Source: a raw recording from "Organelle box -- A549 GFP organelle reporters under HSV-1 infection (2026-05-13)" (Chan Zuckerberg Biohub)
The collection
Live A549 human lung adenocarcinoma cells, each well carrying one of eight GFP-tagged organelle markers, uninfected or given mCherry-tagged herpes simplex virus 1 (HSV-1) at MOI 3, imaged by spinning-disk confocal every 3 h. It was made to record organelle reporters alongside infection.

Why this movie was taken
It is one of 15 infected fields for the COG8 marker (well C3); 9 uninfected fields (well D3) are the control. It was not chosen for what it shows. Four panels of one field: top left, GFP-COG8, a Golgi marker (the archive's maximum projection, which may not span the full cell depth); top right, label-free phase reconstructed from brightfield, one plane; bottom left, virus mCherry, which fills infected cells, one plane; bottom right, Hoechst (DNA), one plane. There are 8 frames, at 0, 3, 6, 9, 12, 15, 18 and 21 h after virus was added; 0.352 µm per pixel. Fluorescence is reduced in size, with fixed contrast and gamma 0.7, so the brightest parts can saturate. Bleaching, drift and focus are uncorrected. Cells can move, divide or detach unseen between frames. Fields of one well may overlap and are not independent replicates.

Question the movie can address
Do the COG8 signal, cell shape, viral mCherry and DNA stain change over 21 h after virus addition, and if so when and in which cells?

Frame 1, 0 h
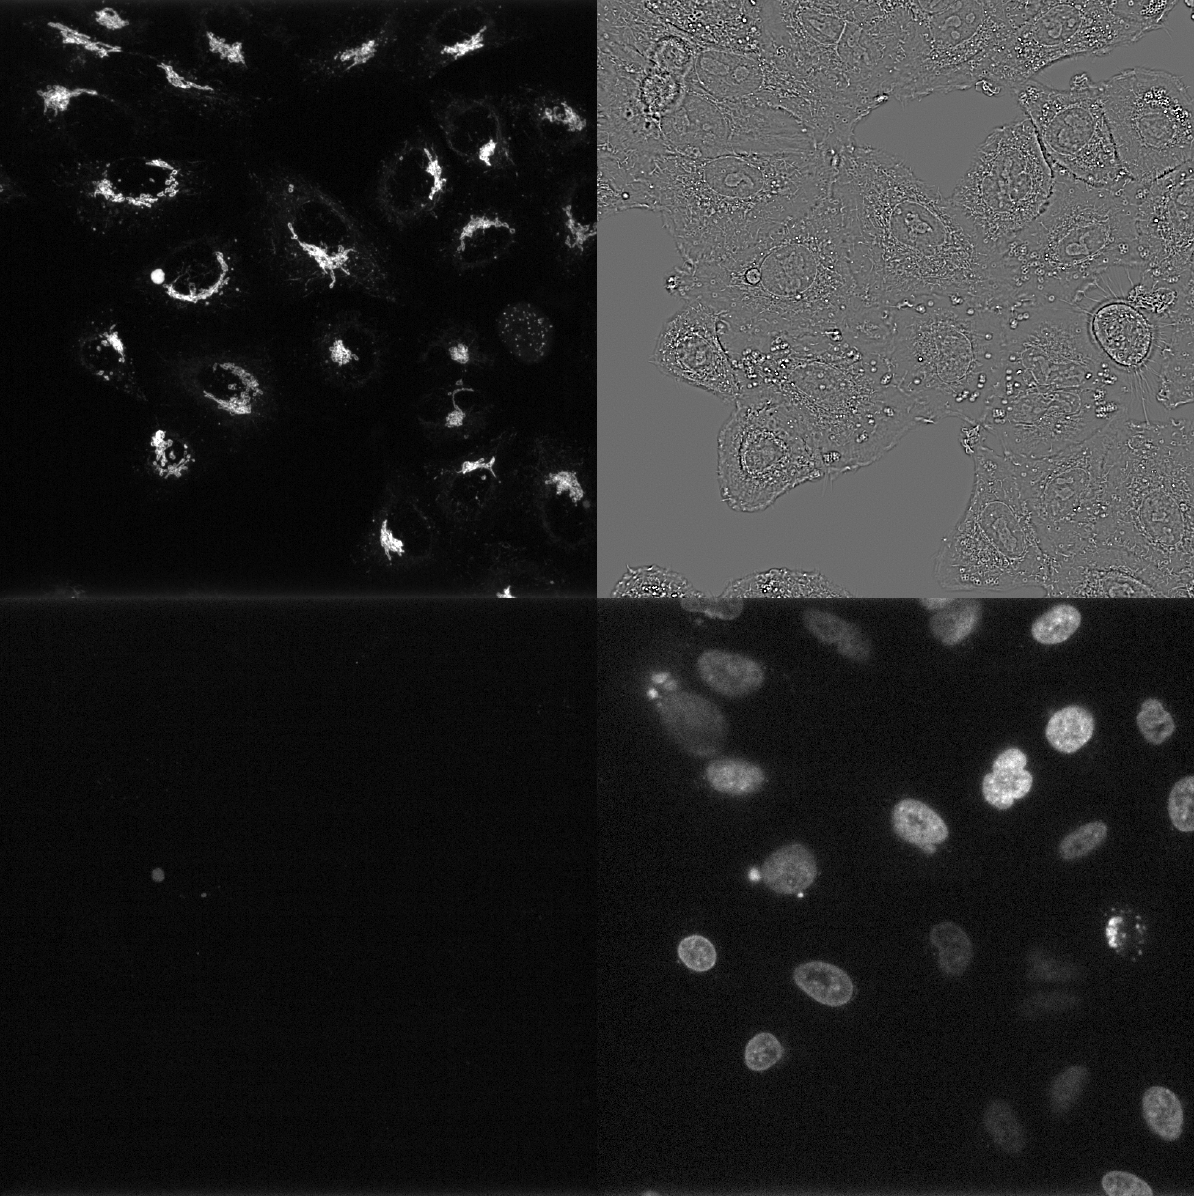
These A549 lung epithelial cells carry GFP on COG8, a subunit of the COG complex, which tethers vesicles returning enzymes between Golgi cisternae and so helps maintain glycosylation. HSV-1 replicates its DNA in the nucleus but depends on Golgi and post-Golgi membranes to process its glycoproteins and envelop its capsids. In other cell types, infection can fragment the Golgi. The experiment asks whether COG8 organization, cell shape and DNA staining change as viral mCherry appears.

The cells still look like a baseline population. Most interphase cells hold COG8 in a compact, juxtanuclear ribbon or an arc hugging the nucleus, as expected when microtubules gather Golgi stacks near the centrosome. They lie flat and spread in a patchy monolayer, with mostly smooth, oval nuclei. One rounded cell, anchored by retraction fibres, has scattered COG8 puncta and clumped DNA with no intact nuclear outline. It is probably in mitosis, when the Golgi normally disperses, so scattered COG8 alone will not prove viral damage.

No cell shows a convincing mCherry fill, consistent with virus having just been added. The small round body beside one nucleus shines in GFP, mCherry and Hoechst alike, so it is probably autofluorescent or dead-cell material rather than viral expression.

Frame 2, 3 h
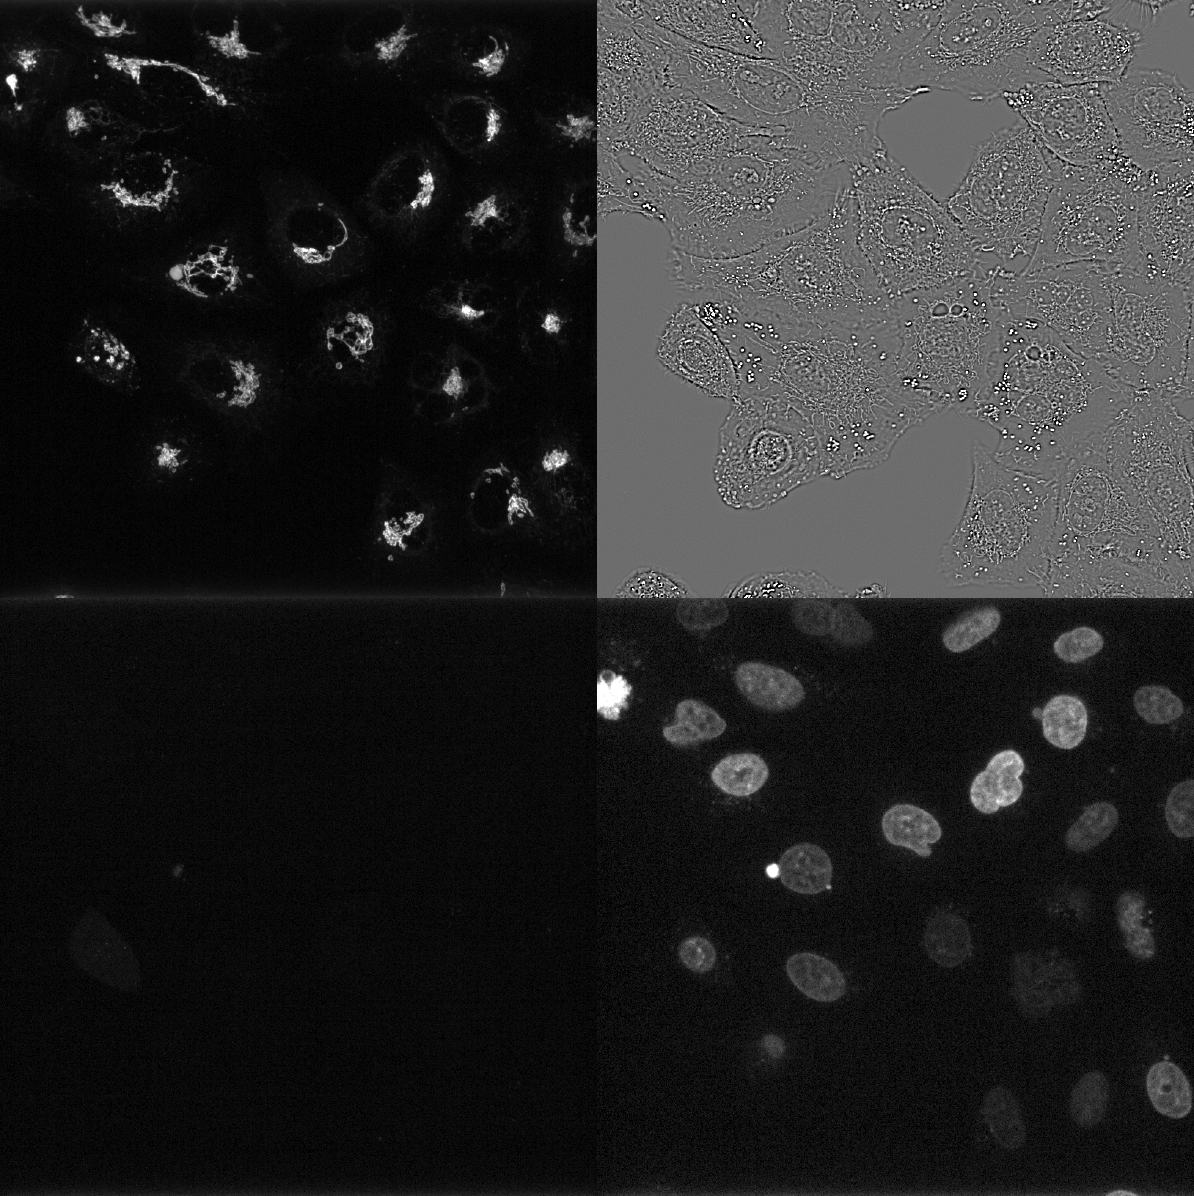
The first cell has begun making viral mCherry. A small cell at the left edge of the patch now carries a faint fill, so virus entry and expression from the viral genome are under way. Its COG8 has changed from a compact juxtanuclear cluster with a trail of puncta to separate, rounded bright bodies, consistent with early Golgi fragmentation. Its nucleus remains round and intact, and the cell is still attached. One cell cannot establish that infection caused the change.

Several mCherry-negative neighbours have also remodelled COG8: one arc has become an open network over the nucleus, and one compact cluster has loosened into loops. They may be infected but below detection, or simply rearranging their Golgi. Most cells keep a juxtanuclear ribbon.

The rounded cell has flattened, with an irregular nucleus and a compact COG8 spot near its former position. That supports mitotic exit and Golgi reassembly, though division itself went unseen.

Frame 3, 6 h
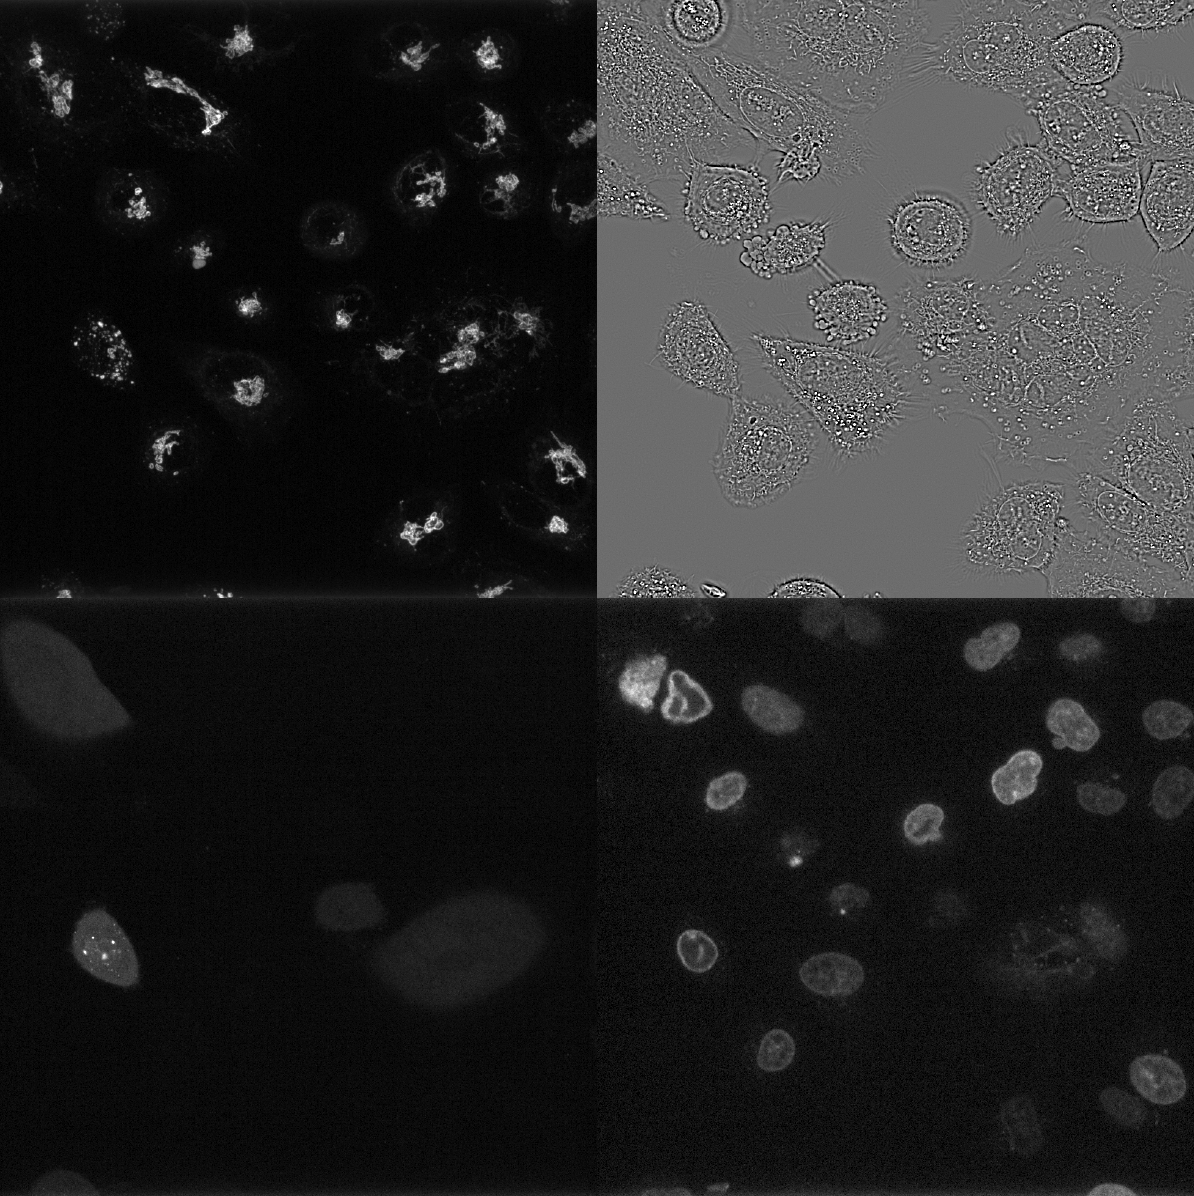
Infection has moved into its nuclear replication phase in the first mCherry-positive cell. Its chromatin has cleared from the nuclear interior into a peripheral rim around one central strand, probably displaced by growing viral replication compartments. Its mCherry fill is brighter and now holds bright foci that lie inside this DNA rim, so reporter is already collecting in the nucleus. COG8 has broken further, from rounded bodies into many scattered puncta.

At least four more cells show faint mCherry. The upper-left one has similarly marginated DNA but still holds coarse COG8 clumps, so Golgi breakup need not accompany chromatin displacement. The neighbour whose COG8 had loosened into loops is now faintly positive yet compact again. One very broad positive cell is continuous in mCherry over ground that 3 h ago held at least three cells with separate nuclei and COG8 clusters, including the one that had just left mitosis. It has probably formed by fusion, although one of those cells already looked multinucleate.

The sheet has come apart: many cells contract, round or bleb, including mCherry-negative ones, so this change may precede detectable expression or have another cause. Two blebbing cells joined by thin strands replace one nucleus, each with a nucleus less than half its size, suggesting a recent division.

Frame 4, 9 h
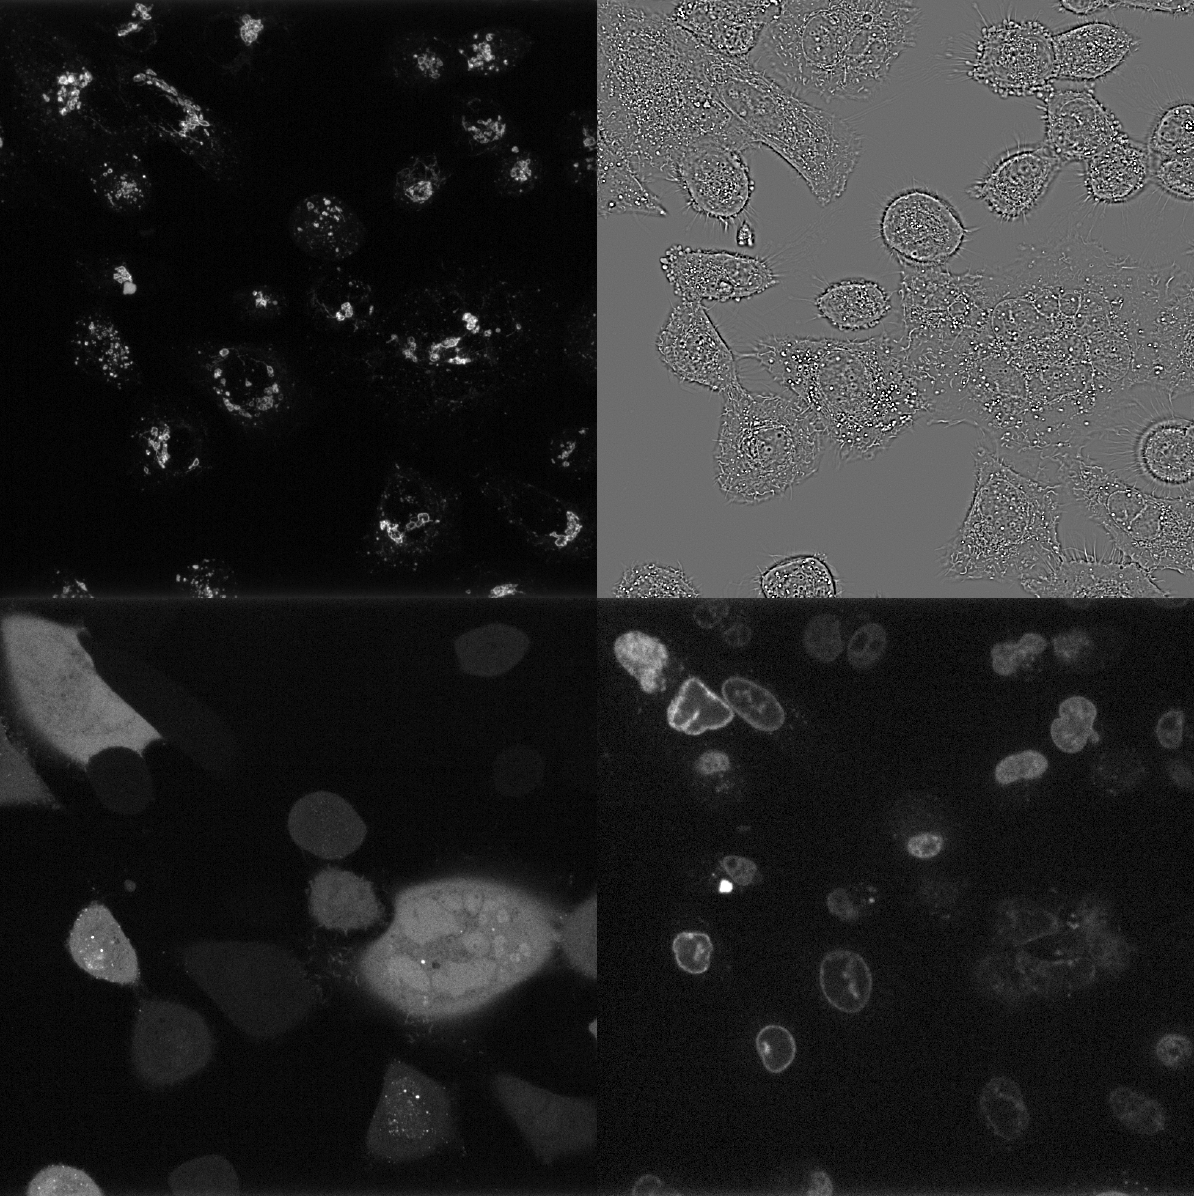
Infection has spread from a few early expressers to much of the field: more than a dozen cells now carry viral mCherry, at very different levels, as expected when cells start expression at different times. The broad cell has brightened strongly, and its fill outlines many rounded compartments over several dim DNA outlines, strengthening the multinucleate reading.

Chromatin margination is spreading too. The central spread cell, the elongated upper-left cell and the one below the first positive cell now show a DNA rim with internal clumps or strands, though their mCherry is faint. Replication compartments probably expand before much reporter accumulates.

COG8 breakup is increasing alongside. The central cell's compact knot has become fragments encircling the nucleus, and the newly positive rounded cell has scattered puncta. The elongated cell keeps a ribbon despite marginated DNA, so nuclear change can come first. The two mCherry-negative blebbing cells hold COG8 compact and have largely lost their blebs, so that earlier blebbing was not terminal.

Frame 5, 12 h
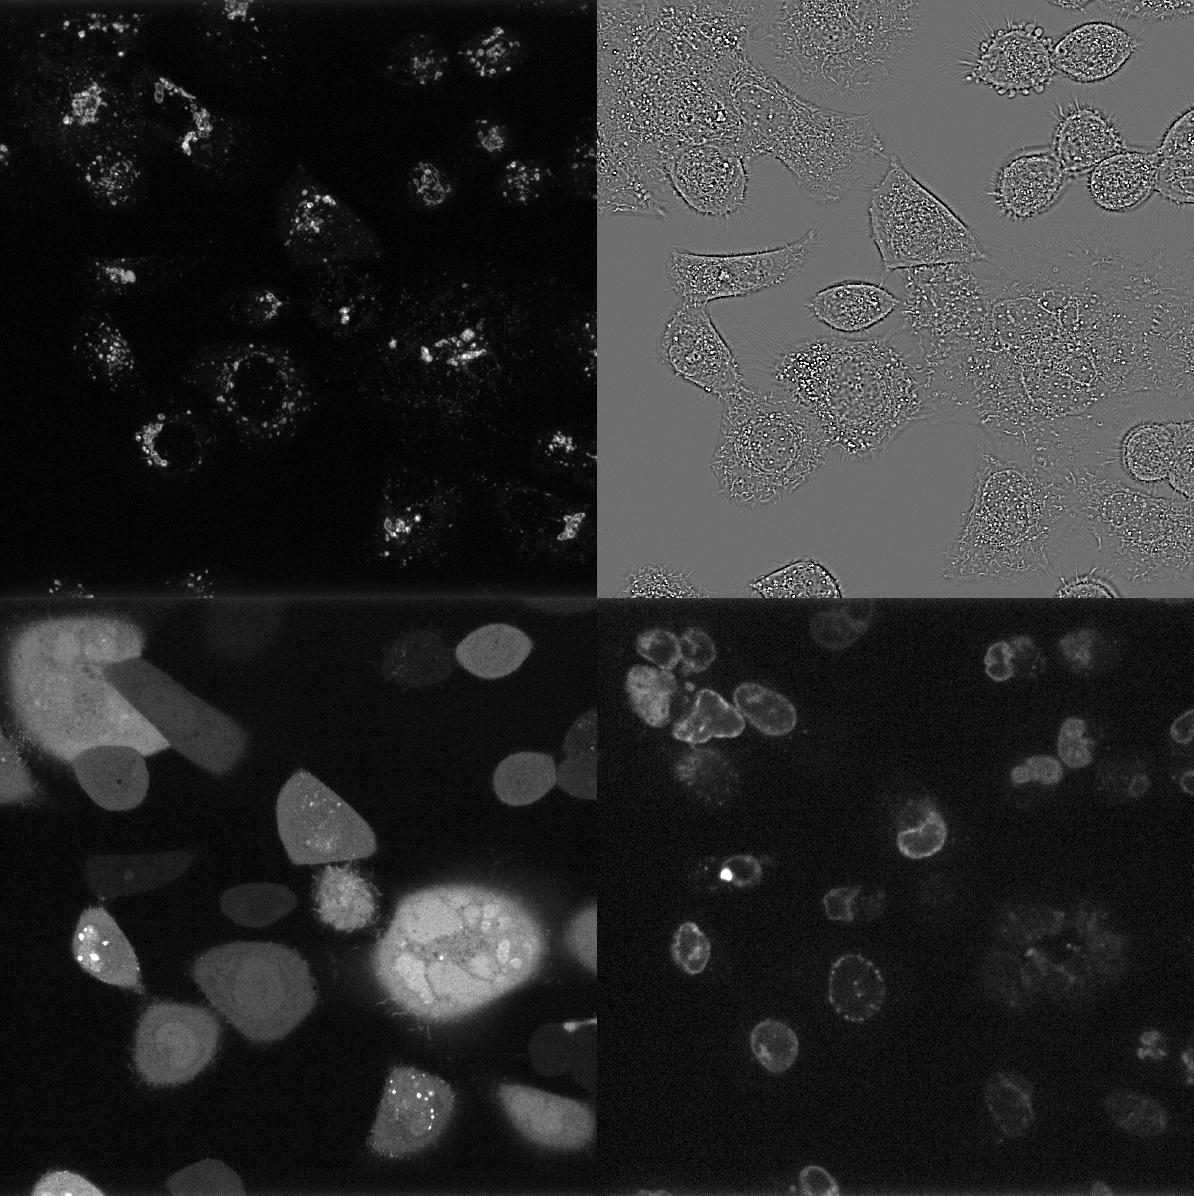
Infection is now nearly field-wide and probably spreading by cell fusion as well as by individual expression. The broad upper-left cell appears to have taken in the neighbour above it: their boundary has gone, mCherry fills the neighbour's former area to a similar level, and four nuclei now cluster together. The adjoining elongated cell keeps a sharp border and a dimmer fill, so it has not mixed. The other multinucleate cell has brightened and contracted.

Chromatin displacement has advanced in the central spread cell: its rim has become beaded and most internal DNA has gone, as expected if replication compartments fill the nucleus. Its COG8 fragments are now finer puncta ringing that nucleus, whereas the cell below gathers COG8 into a crescent. In the first positive cell, the mCherry foci within the DNA rim have enlarged, so reporter is still collecting in its nucleus.

Three touching rounded cells near the upper right differ tellingly: the mCherry-positive one has scattered COG8 puncta, while its two negative neighbours keep more coherent tangles. Rounding alone therefore does not scatter the Golgi. The rounded cell above the large multinucleate one has respread with marginated DNA. At the lower right, a rounded cell has become two adjoining ones with lobed DNA and faint mCherry, probably after an abnormal division.

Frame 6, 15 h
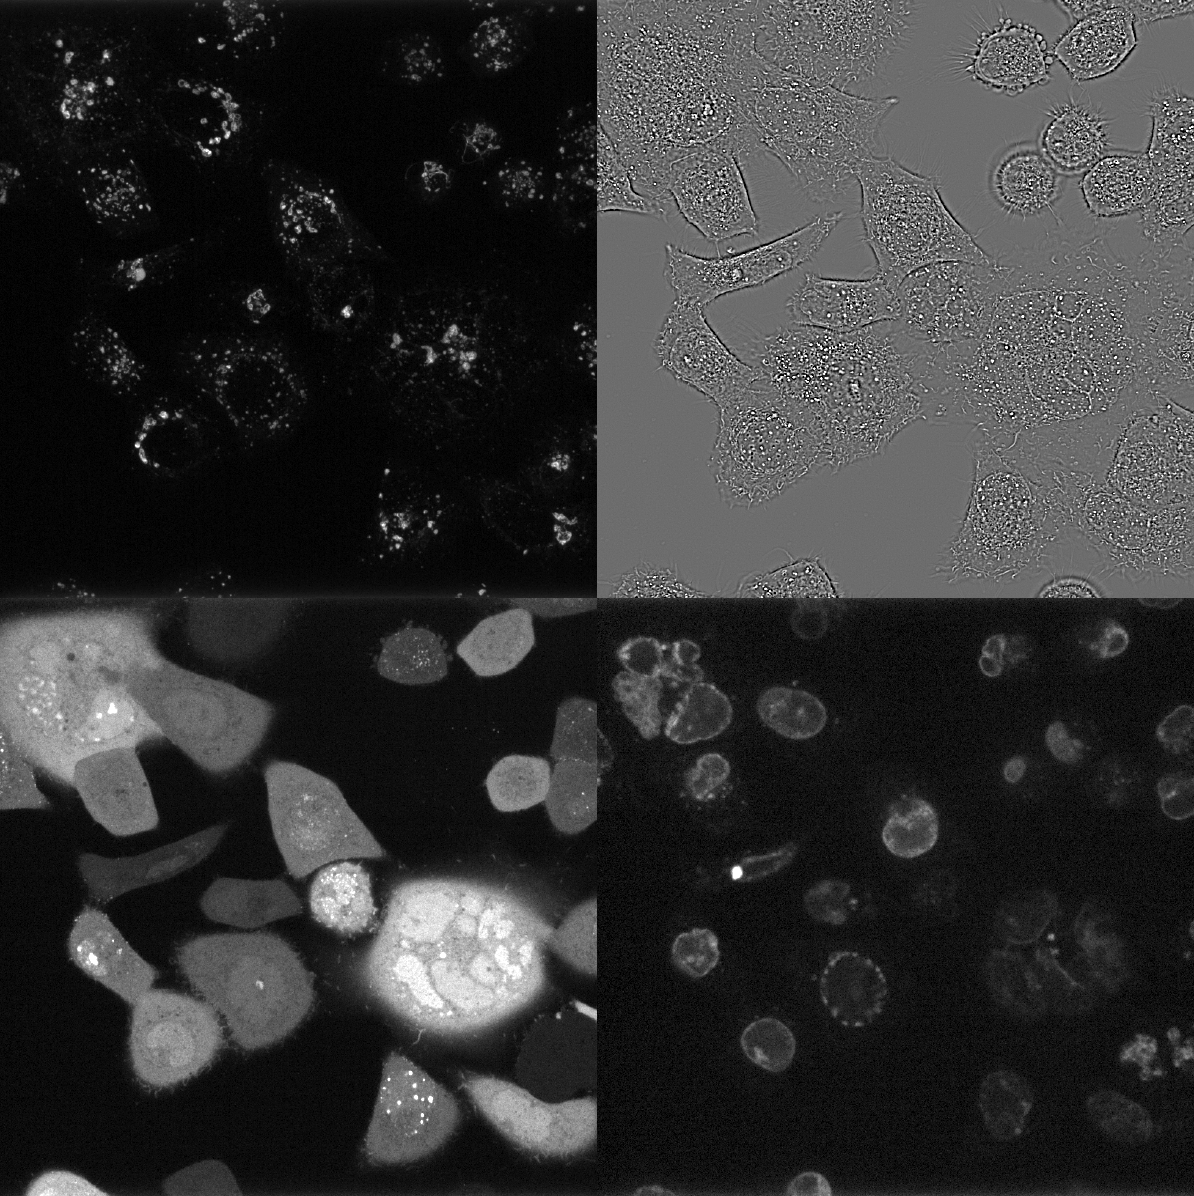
Infected nuclei are still accumulating viral reporter, and more cells now show it as foci. mCherry foci lie over nuclei in the upper-left fused cell, and a single new focus sits inside the central cell's beaded DNA rim. The cell below has a nucleus brighter than its cytoplasm, as it did before. The protein may collect at replication or capsid-assembly sites, or aggregate there. The central nucleus has also enlarged, from roughly 400 to 500 µm² in section, as expected if replication compartments are expanding within it.

The elongated cell beside the fused one has widened and brightened to about 60% of its neighbour's level, but their border remains a step only 2 to 3 µm wide. A soluble reporter should even out quickly through an open fusion, so the cell has more probably raised its own expression. Its COG8 ribbon has broken into rounded bodies along the same arc, so Golgi breakup has followed chromatin margination here. The crescent in the cell below is also thinner and more beaded.

Several cells have respread, so late infection has not yet meant general detachment.

